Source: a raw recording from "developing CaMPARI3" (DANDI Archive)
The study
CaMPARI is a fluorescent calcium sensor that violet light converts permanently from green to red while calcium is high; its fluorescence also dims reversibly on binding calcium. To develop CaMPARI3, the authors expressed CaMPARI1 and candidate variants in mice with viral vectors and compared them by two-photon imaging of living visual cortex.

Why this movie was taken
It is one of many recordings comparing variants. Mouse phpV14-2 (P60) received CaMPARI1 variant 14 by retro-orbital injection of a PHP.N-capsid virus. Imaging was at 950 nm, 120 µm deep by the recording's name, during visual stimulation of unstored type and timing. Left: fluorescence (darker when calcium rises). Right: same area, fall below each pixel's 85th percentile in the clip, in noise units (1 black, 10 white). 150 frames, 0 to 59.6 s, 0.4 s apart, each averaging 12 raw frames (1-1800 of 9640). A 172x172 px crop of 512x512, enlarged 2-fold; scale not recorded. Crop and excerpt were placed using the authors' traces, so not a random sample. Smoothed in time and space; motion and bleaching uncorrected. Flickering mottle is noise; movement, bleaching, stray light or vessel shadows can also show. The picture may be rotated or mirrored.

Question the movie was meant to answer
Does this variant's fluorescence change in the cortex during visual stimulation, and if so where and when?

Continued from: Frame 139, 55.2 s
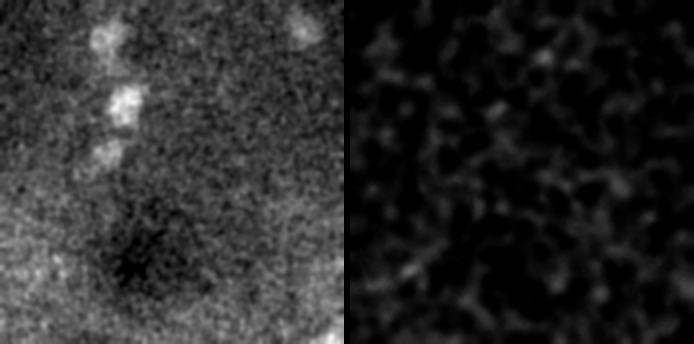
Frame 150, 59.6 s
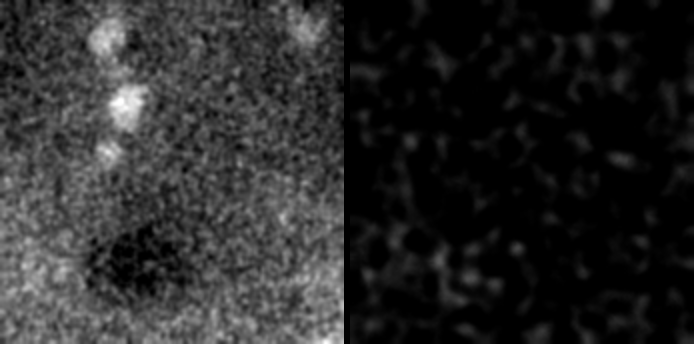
The responsive neurons stay near rest to the end, with calcium probably low: the uppermost and brightest cells brighten slightly and the neuropil follows, its mesh thinning to its emptiest by 58.8–59.6 s. The far-corner cell dips weakly near 58.0–58.4 s, with a faint matching loss on the fall map, and returns by 59.6 s; alone and close to noise, this is not a convincing response.

The dark patch keeps its size within noise, so the grainy spots along its rim do not show a vessel widening or a new optical slice.

Overall, this variant probably reported repeated, cell-specific calcium rises about every 8 s, strongest near 12–40 s, weaker near 44–48 s and doubtful near 54 s. The neurons return to almost the same resting level at about 26, 43 and 59 s, so bleaching does not cause these rounds. That level is still about 20–33% below the brightness of the first few seconds, most of it lost near 4–5 s, so a lasting loss of sensor brightness is likely as well. Without stimulus times, visual drive is plausible but unproven.

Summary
CaMPARI1 variant 14 dims when spiking lets calcium into a neuron, and brightens as pumps clear the calcium and the sensor releases it. The labelled tissue is brightest in the first 3 s. Near 4–5 s all three responsive neurons and the neuropil fall steeply, and none regains its starting level: the cells later rest about 20–33% below it. Further rounds of dimming begin near 12, 20, 26.8, 34, 44 and 53.6 s. The uppermost cell of the row, the brightest cell and the far-corner cell take part most strongly near 12.8–17 s and 27–33 s. The fourth round, 34–40 s, is mainly in the two row cells; the fifth, 44–48 s, is weaker but reaches all three; the last is brief and even. Most falls take one to three seconds and recovery two to four, as expected from calcium entry and slower clearance. Neuropil dims in every round.

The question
Yes, fluorescence changes, most convincingly in three cell bodies. At 14.0 s the uppermost and far-corner cells stay dim while the brightest recovers; at 31.2 s the far-corner cell is still nearly lost in the neuropil as the brightest recovers. Such separate time courses, with a nearly unchanged lowest cell, fit neuronal calcium better than bleaching or a field-wide brightness change. The cells do not shift sideways measurably, and the other bodies flicker no more than noise allows, so movement is a weak rival; small focus changes cannot be excluded. The 54 s dip is weak evidence because cells and neuropil dim and recover together. The neuropil is lowest near 5, 13, 21, 29, 37, 45 and 54 s, a rhythm of about 8 s. An earlier CaMPARI1 study in visual cortex used 4 s gratings followed by 4 or 8 s of grey screen (PMC9871923), so a visual cause is plausible. Without stimulus times it remains unproven.

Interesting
1. The neurons join in different combinations and strengths. The uppermost cell leads the brightest one by almost a second in the third and fourth rounds; the far-corner cell responds strongly in the third and only weakly and late in the fourth. They may differ in spike threshold or preferred stimulus direction. Confidence is moderate for the difference, low for its cause. Repeated, timed gratings of several directions would test it.

2. The opening fall does not reverse. It may combine a first stimulus response with lasting bleaching or light-driven switching of the sensor, which is known to have light-switchable bright states (PMC6202339). The lowest cell loses less than the others, so the loss is not even. Confidence is high that the loss persists, low for its cause. Imaging without a stimulus, with a calcium-independent reference label, would separate these.

3. Cellular responses shrink after the third round while the rhythm continues. Adaptation, changing stimulus direction or lower drive could do this; the lowest cell's near silence could reflect the same tuning or a poorly responding sensor. Confidence is moderate for the decline, low for its cause. Averaging responses by stimulus over the full recording would test it.

